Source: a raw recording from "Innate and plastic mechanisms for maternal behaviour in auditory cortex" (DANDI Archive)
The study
Pups away from the nest emit ultrasonic distress calls, and virgin female mice can learn to retrieve them while co-housed with a mother and litter. The authors imaged calcium in excitatory or inhibitory auditory cortex neurons of female mice during pure tones, recorded pup calls and calls morphed in tempo, to ask how much cortical call sensitivity is innate and how experience and oxytocin shape it.

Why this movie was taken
NV120 is a control, a pup-naive virgin never co-housed, imaged on three consecutive days to control for hearing calls under the microscope; this is day 3. Pup calls with altered intervals between syllables were played; sound times are not stored. One grey panel shows in vivo two-photon imaging of a calcium indicator (not named) in excitatory neurons; a cell brightens as calcium rises with firing. Imaging was at about 3.9 frames per second; the clip lasts 58.11 s (228 frames, from raw frames 432-665 of 1220). It is a 7-frame (1.8 s) running mean, smoothed, with fixed contrast and no motion or bleaching correction; brief events are blurred and fine flicker is photon noise. Scale not recorded; the view may be rotated or mirrored.

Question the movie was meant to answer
Do excitatory neurons in this naive control change brightness while tempo-morphed calls are played, and if so, which cells and when?

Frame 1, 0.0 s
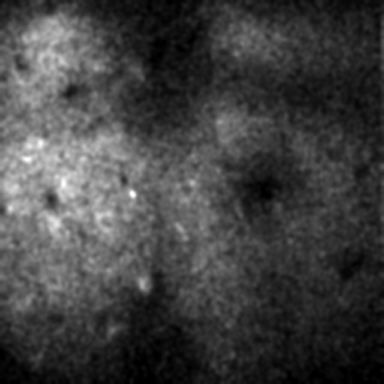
Excitatory neurons in the auditory cortex of a pup-naive virgin female fill this field, their cell bodies set in a felt of dendrites and axons (neuropil) that carries the same calcium indicator. When such a neuron spikes, voltage-gated channels admit calcium, the indicator brightens within a fraction of a second, and the signal fades over a second or so as pumps clear the ion. Thalamic and local cortical inputs drive these cells, while inhibitory neurons, unseen here, generally keep firing brief and sparse. The experiment asks whether pup calls with altered syllable spacing recruit cells in a female who has not learned what calls mean.

At this moment most of the population looks quiet, with resting fluorescence in the neuropil and few cells standing out. One faint ring is probably a soma whose indicator is excluded from the nucleus. Several compact bright spots, including a small intense one beside a dark gap and a larger body near the dim margin, could be active cells or processes, or simply strongly labelled ones; a single frame cannot separate these. The small dark holes are probably vessels in cross-section or unlabelled cells, and the broad dark zones are probably shadows of surface vessels, so activity beneath them would be under-reported.

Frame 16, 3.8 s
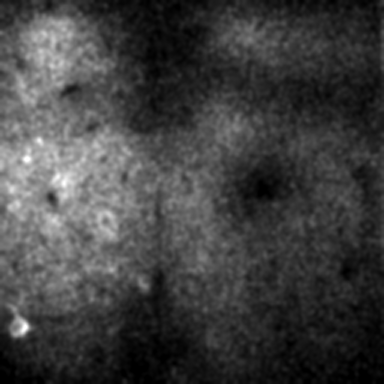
One excitatory neuron near the dim margin has probably fired a burst. Its soma is absent at first, shows as a faint ring from about 2 s, then brightens steeply between 3.1 and 3.8 s, while its neighbours and the surrounding neuropil hardly change. The signal fills the cytoplasm around a darker nucleus and a process leaving the cell, probably a dendrite, where back-propagating spikes can open calcium channels. The running mean blurs the true onset, and without sound times this could be a call response or spontaneous firing.

The cell's first faint appearance is a different matter. Between about 0.5 and 2 s the intense spot by the dark gap vanished, the body near the dim margin faded and dark gaps changed shape, so the tissue probably moved in depth. Those losses are not evidence of neurons falling silent. The ring noted earlier is now clearer and fits a nucleus-excluded soma, but focus alone could explain that.

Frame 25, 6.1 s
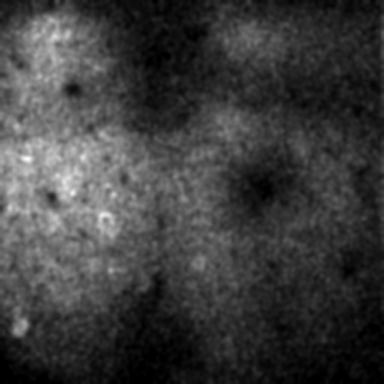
The neuron near the dim margin is probably returning toward rest as its burst ends. Its soma stays bright until about 4.6 s, drops clearly by 5.1 s and keeps dimming to 6.1 s, while the process leaving it fades to a trace. Pumps and exchangers in the plasma membrane and endoplasmic reticulum would be clearing the calcium, and thin dendrites usually clear faster than somata because they have more membrane per volume.

The decay is not a clean measure of clearance, though. The running mean stretches it, and the tissue seems to be drifting in depth again: a dark gap changes from a slit to a round hole, and the dark nucleus of this soma is lost, as if the plane now cuts nearer the cell's edge.

The ring-shaped neuron becomes sharper and modestly brighter from about 5.1 s, and a faint body appears across the dark stripe. Both could be weak activity, but drift explains them as well. No widespread population response is visible.

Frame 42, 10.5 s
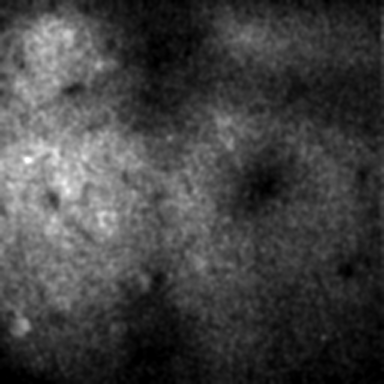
The neuron near the dim margin finishes its decay, nearing background by 8.2 to 9.0 s, as expected if calcium pumps outpace any new influx. Its soma then brightens again, faintly at 9.7 s and clearly by 10.5 s, as a broader, filled disc with no dark nucleus. This could be a second, weaker burst, but the optical plane is probably moving at the same time: the upper dark hole stretches into a slit, an oblique dark streak, probably a capillary, becomes clearer, and faint bodies emerge by the dark margin. A new slice through the same cell could therefore explain part or all of the rise.

The ring-shaped neuron holds a steady rim until about 8.2 s, then breaks into patches as the plane shifts. That plateau favours focus on resting, nucleus-excluded indicator over the weak activity considered earlier. The small intense spot farther up persists throughout, so it is probably a strongly labelled structure. From about 10 s the neuropil also starts to brighten across the whole field, by about 4% at 10.5 s. Neuropil calcium pools the activity of many axons and dendrites (PMC5519560), so this could be a shared input arriving, but movement could also produce it.

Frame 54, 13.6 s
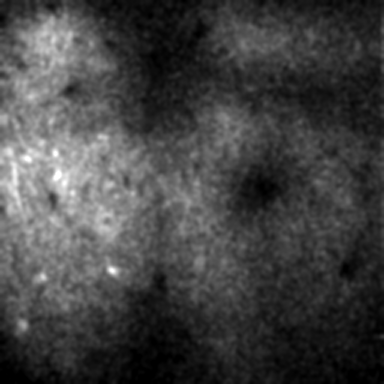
The cortical neuropil is brighter than before across the whole field, by about 6% near 11 s and again by 13.8 s, with a partial dip near 12.3 s. That could be a modest volley of activity in many axons and dendrites, but the tissue is probably also shifting in depth, so this is weak evidence for a call response. An intense spot beside the larger dark gap grows from about 11.5 s and stands out by 12.5 s. It lies at a different site from the spot lost early in the movie, which sits by another, smaller gap. By 13.1 s a long thin neurite, probably a dendrite or axon, and two compact bodies near the dim tissue emerge, and they sharpen by 13.6 s. Over the same interval the oblique dark streak is lost and the ring-shaped neuron regains a clear dark nucleus. Those last two changes fit refocusing, while the neurite and brightest spots could be carrying a calcium rise as well.

The neuron near the dim margin stays a bright disc from about 11.3 to 12.5 s, then falls to half its height by 13.3 s. Its half-decay, about 1.3 s, matches that of the first burst, so a second, weaker burst is as plausible as a focal change. The absence of a nucleus and of a clearly lit process keeps focus in play.

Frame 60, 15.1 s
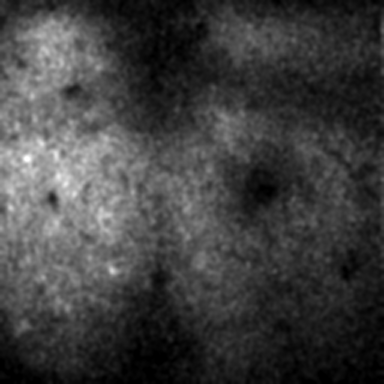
The shared brightening subsides while most of the newly seen processes leave the picture, probably partly because the brain has moved back in depth, so their dimming does not show neurons falling silent. The neuropil falls from about 6% above its usual level to about 1% by 15.1 s. The neurite holds until about 14.3 s and is gone by about 14.8 s, while the smaller compact body fades with it. The ring-shaped neuron loses its clear dark nucleus and an oblique dark streak, probably a capillary, returns. Calcium clearance could dim an active process, but it would not hide a nucleus or reveal a vessel.

The brighter compact body near the edge of the bright tissue behaves differently: it is still distinct at 15.1 s, after the neurite has vanished. One step in depth would be expected to remove such small structures together, so some calcium decay probably contributes there. The neurite was visible for about as long as the averaging window, so the underlying event was probably brief, perhaps the animal moving, a burst of shared input, or both. The intense spot farther up stays bright throughout, which supports strong labelling.

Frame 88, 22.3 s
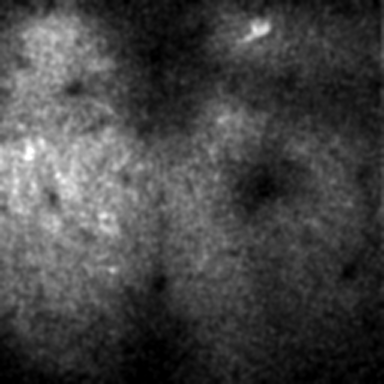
An excitatory neuron, or part of one, in the patch beyond the broad vessel shadow has probably fired a burst while the surrounding neuropil brightens. It is indistinguishable from neuropil at 20.0 s, shows faintly at 21.0 s and is intense by 22.3 s, a compact body with a short tapering process and no clear nucleus, so it may be a dendritic segment or a soma cut off-centre. Spikes opening calcium channels would give this steep rise. From about 21 s the neuropil climbs across the whole field, by about 7% at 22.3 s. Neuropil pools axons and dendrites from many neurons (PMC5519560), so the burst may ride on broad shared input. The ring-shaped neuron keeps its nucleus in view from about 16.4 s onward, which argues against a large depth jump, though a smaller shift could contribute.

Elsewhere, a small spot near the edge of the bright tissue rises from about 19.5 s, peaks near 20.7 s and is almost gone by 22.3 s. It lies at the same site as the intense spot that opened the movie. Two other small spots, in the dim tissue and beyond the large dark zone, flare near 20 s too, so a brief focal change is as likely as local calcium. The intense spot I called persistently labelled weakens by 21.0 s, then returns larger and elongated, so that view is less secure. Strongly active cells look sparse, and the relation of the neuropil rise to calls remains unknown.

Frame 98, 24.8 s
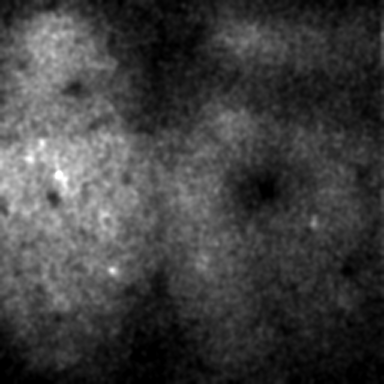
The whole field of neuropil reaches its strongest brightening so far, about 9% above its usual level near 22.8 to 23.0 s, then returns to that level by 24.8 s. It rises nearly everywhere and in proportion to local brightness, as a broad volley in axons and dendrites would do, though movement or an illumination change could mimic it. The neuron or dendritic segment beyond the broad vessel shadow peaks within this rise, near 22.5 s, and is probably clearing calcium afterwards: it weakens through 23.0 s and merges with the neuropil by about 24.1 s.

As it starts to fade, two compact structures brighten almost together between 22.3 and 22.8 s, one beside the larger dark gap and one near the edge of the bright tissue. They are the same sites that lit up near 13.6 s, and part of the thin neurite returns faintly from about 22.5 to 23.6 s. Shared input could have triggered calcium entry in them during both neuropil rises. However, the gap becomes rounder and the ring-shaped neuron loses its nucleus by 23 to 24 s, so a small depth shift is a serious rival.

The edge structure peaks near 23.8 s and dims by 24.8 s, while the one by the gap stays bright with a short process. The intense cluster farther up is bright from about 22.5 to 23.8 s, then breaks into fading spots, further weakening my claim of constant labelling.

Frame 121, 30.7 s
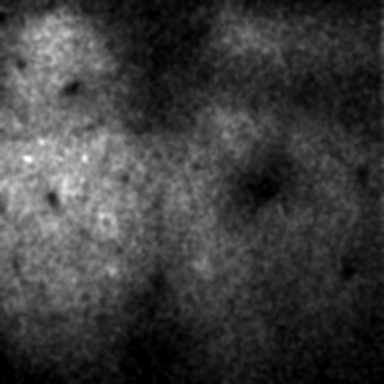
The compact structure by the dark gap probably receives a further calcium influx, then clears it. At 25.9 s its bright body intensifies and the attached process, probably a dendrite, becomes thicker and longer. Both weaken by 26.9 s, break into dim spots by 27.6 s and merge with the neuropil by about 28.7 s. The spot near the edge of the bright tissue is still strong at 25.9 s and fades over much the same period.

The shared decline could mean common input ending, with pumps restoring low calcium in both. But the gap lengthens into a slit as they fade, so a depth shift remains a strong rival. The ring-shaped neuron keeps its nucleus and sharpens, unlike in the earlier jolt, which makes an identical movement less likely.

One spot of the upper cluster stays bright throughout, so strong labelling again fits that spot, though not the whole cluster. A new small spot nearby at 30.7 s is too recent to interpret. The neuropil shows no broad response.

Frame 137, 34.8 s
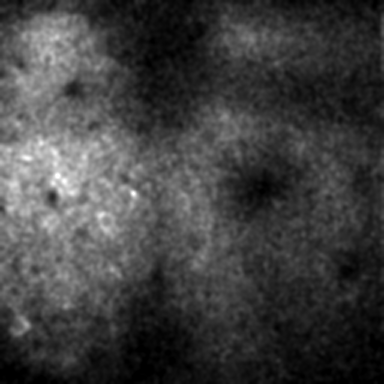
Excitatory structures beside the dark gap are probably taking in calcium again. A spot emerges there at about 32.0 s, is bright by 32.8 s and becomes a close pair by 33.5 s, probably neighbouring pieces of dendrite or axon. The pair then weakens by 34.8 s. Its rise begins while the ring-shaped neuron still shows a sharp, dark nucleus, so a calcium influx is more plausible here than in the earlier jolt.

After 33 s the plane probably shifts too: that nucleus blurs, the gap rounds and the strongly labelled upper spot dims. Against this background a soma near the dim margin, probably the neuron that fired early on, appears as a faint arc at 33.5 s and a clear nucleus-excluded ring by 34.8 s. A burst, refocusing or both could explain it. The same holds for a small spot at the bright tissue's edge, which returns from about 34.3 s at the site that was bright at the start and again near 20.7 s.

The small spot from 30.7 s fades by about 32.8 s. No clear population-wide surge accompanies these changes.

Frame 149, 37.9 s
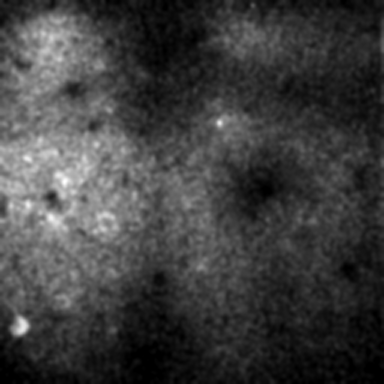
The excitatory neuron near the dim margin has almost certainly fired another burst, stronger than its first. Its nucleus-excluded ring brightens at 35.3 s, the whole soma is intense by 36.4 s, and it holds near 36.9 s before dimming by 37.9 s. The attached process, probably a dendrite, lights up with the soma and fades to a trace earlier, repeating the pattern of the first burst. The ring-shaped neuron keeps its nucleus during the rise, so calcium influx is now favoured over the refocusing I left open at 34.8 s.

The returning edge spot peaks around 35.3 to 36.1 s and is nearly gone by 36.9 s, so it overlaps this rise without following its course. From about 36.4 s a spot brightens between the broad vessel shadow and the large dark zone, possibly a local calcium rise. From about 37 s another structure begins to brighten beside the dark gap, on the side opposite the earlier pair, which may be the start of a calcium rise in a separate site. Meanwhile the gap changes shape and a faint new ring appears toward the dim tissue, so some depth drift is likely. Activity in single cells remains sparse, and its link to calls is unknown.

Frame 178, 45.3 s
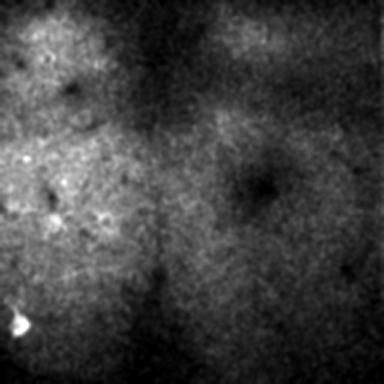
The margin neuron has probably cleared most of its calcium and then fired again. Its soma dims steeply by 39.2 s and stays a faint body until about 43.8 s, then becomes intense with a bright tapering process, probably a dendrite, by 45.3 s. This rise comes close to the one peaking near 36.4 s, and the brightest parts of the soma are clipped in both, so they cannot be ranked. A faint thin neurite emerges across nearby tissue at 45.3 s, so a small depth shift may add to the brightening, but the ring-shaped neuron still shows its nucleus.

While the margin neuron was fading, the structure across the dark gap from the earlier pair probably took in calcium: its body brightens by 39.2 s, peaks near 40.4 s with short processes, and decays to a modest glow by 44.0 s. These staggered courses suggest the two are not simply following one shared drive. The spot that was bright at 37.9 s is nearly gone by 39.2 s. Another small spot, beyond the large dark zone, flares with a faint neurite from about 38.4 to 39.9 s at a site last seen near 20 and 25 s, so local activity or a returning focal plane could explain it. The neuropil shows no clear surge.

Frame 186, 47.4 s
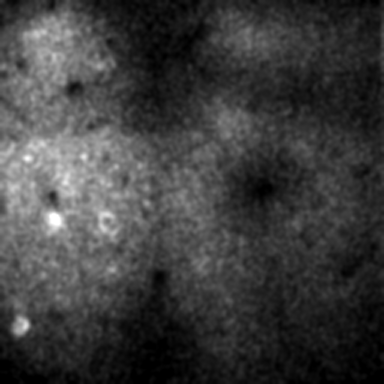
The margin neuron is probably ending its burst while the structure beside the dark gap takes in calcium. The margin soma peaks near 45.6 s, falls steeply from 46.3 s and is a dim disc by 47.4 s. Its process is nearly gone by 46.6 s, so the dendrite again seems to clear before the soma. The gap structure climbs from its modest glow to a peak around 46.6 to 46.8 s, then loses its short processes while its body stays bright. Those radiating processes suggest a small soma or a dendritic branch point.

The gap structure also rose as the margin neuron faded around 39 s, but its peak lagged by nearly 4 s then and by only about 1 s now, so a fixed link between them is unlikely.

Some depth drift continues: the thin neurite is lost by about 46.1 s, the gap rounds, and small spots swap. The ring-shaped neuron's crisper rim is therefore probably focal. The neuropil shows no surge.

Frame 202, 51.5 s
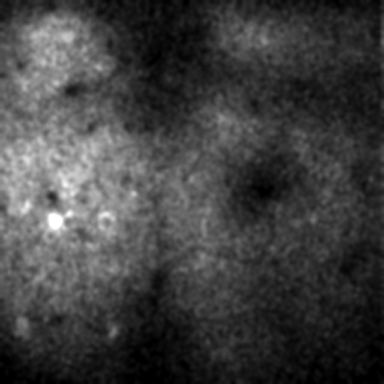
The structure beside the dark gap has probably cleared one calcium load and taken in another. Its body shrinks and dims steadily from 47.4 to 49.4 s, levels off through 50.7 s, then becomes intense and compact by 51.5 s with a short bright process or adjoining bead on one side. The ring-shaped neuron keeps its nucleus throughout, so renewed firing that opens calcium channels is more likely than refocusing alone.

The margin neuron meanwhile fades to a faint soma by about 49.4 s and stays there. It does not join the new rise, which further weakens the idea of one shared drive.

Some depth drift probably contributes. The strongly labelled upper spot weakens by 50.2 s and is lost by 51.5 s, as spots emerge near the gap and in the dim tissue. The neuropil around the gap looks slightly brighter at the end, but too little to claim broad recruitment, and without sound times none of this can be assigned to calls.

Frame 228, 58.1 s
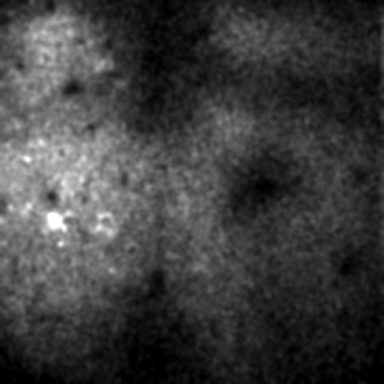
The structure beside the dark gap probably finishes one calcium transient and begins another. Its body and side process are brightest near 52.5 to 53.0 s. The process is lost by 53.8 s, and the body shrinks and dims to a small patch by 57.1 s, as if pumps were clearing calcium. By 58.1 s it is intense again, with short processes and a separate bead.

Depth drift remains a serious rival: the gap lengthens into a slit as the structure dims and rounds as it recovers, a pairing also seen around 28 s. The ring-shaped neuron blurs by 55.8 s, but its nucleus returns by 57.1 s while the structure is still dim, so focus may not explain everything. That neuron's rim ends brighter and patchy, from weak activity or overlapping neurites.

The margin neuron fades into background by 57.1 s. The small spot beyond the large dark zone, last seen near 39 s, is bright again from about 51.7 to 53.5 s, along with the gap structure as it was then; either shared activity or a returning plane could pair them. A short process in the upper bright patch lights up from about 56.3 s and peaks near 57.3 s. The upper spot's quick return suggests its loss was focal. Activity here looks sparse and staggered, and the neuropil shows none of the broad surge seen near 23 s; any relation to calls cannot be determined.

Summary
Excitatory neurons here rest in a glowing neuropil. A cell brightens when spikes admit calcium and dims as pumps clear it. The margin neuron probably fired early, peaking at 4.6 s and nearing background by 8.2 to 9.0 s. A weaker rise near 12 s may be a small burst or a focal change. It burst again near 36.7 and 45.6 s.

The neuropil brightened across the whole field by about 6% near 11 and 13.8 s and by about 9% near 23 s. A cell or dendrite beyond the vessel shadow peaked within the largest rise, at 22.5 s, and faded by 24.1 s. A thin neurite and several compact structures appeared at 13.6 s. Two of them, beside the larger dark gap and at the bright tissue's edge, returned from 22.5 s with a fainter neurite and faded by about 28.7 s.

The structure active from about 37 s lies across that gap from the 24.8 s spot, so they are separate sites. It peaked near 40.4, 46.8 and 53 s and was rising again at 58 s. The opening intense spot sits by another, smaller gap, and its site lit again near 20.7 and 35.8 s.

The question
The movie answers this partly. Some excitatory neurons do change brightness. The margin neuron is clearest, dim at 13.6 s, absent at 24.8 s and intense with its process at 45.3 s. The later gap structure goes from a modest glow at 45.3 s to intense at 58.1 s, probably through renewed calcium entry. The event near 22.3 s is probable. The paired spots at 13.6 and 24.8 s are weaker evidence: small depth shifts can dim or reveal structures this size, more than they affect somata (PMC7318612).

There was also a shared signal. Neuropil pools many axons and dendrites (PMC5519560), so the rises near 11 to 14 and 23 s may be population activity. Movement or an illumination change could mimic them, and rises of similar size occur in other naive mice. Whether calls caused any rise cannot be determined, since sound times are missing. The clip alone also cannot show how experience or tempo alters responses.

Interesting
1. Field-wide neuropil rises may recur. A second recording of this mouse on the same day, also with tempo-morphed calls, brightened by about 6 to 8% near 2, 13, 23, 33, 44 and 54 s, roughly every 10.4 s. This clip shows only a weaker tendency, near 11 s. A repeated sound would fit, as would a rhythm in arousal or movement. Confidence is moderate for the rhythm in that recording and low for its cause. The sound log, a motion trace and silent trials would decide it.

2. The later gap structure peaked about every 6 s (40.4, 46.8 and 53 s, then rising at the end). This could reflect a repeated sound, an intrinsic rhythm or periodic tissue motion. A distant small spot flared near 39 and 52.5 s but not near 46.8 s, so one shared movement would not explain every event. Confidence is low to moderate, with only three complete events.

3. The margin neuron's process faded before its soma after all three bursts; in the first, it fell to half in about 0.8 s against 1.3 s. A higher surface-to-volume ratio is known to speed calcium decay (PMC2034355, comparing spines with dendrites), but the process is dim and the soma partly clipped. I am fairly sure of the order and unsure of the cause. Faster imaging with a depth-stable reference dye would separate these.

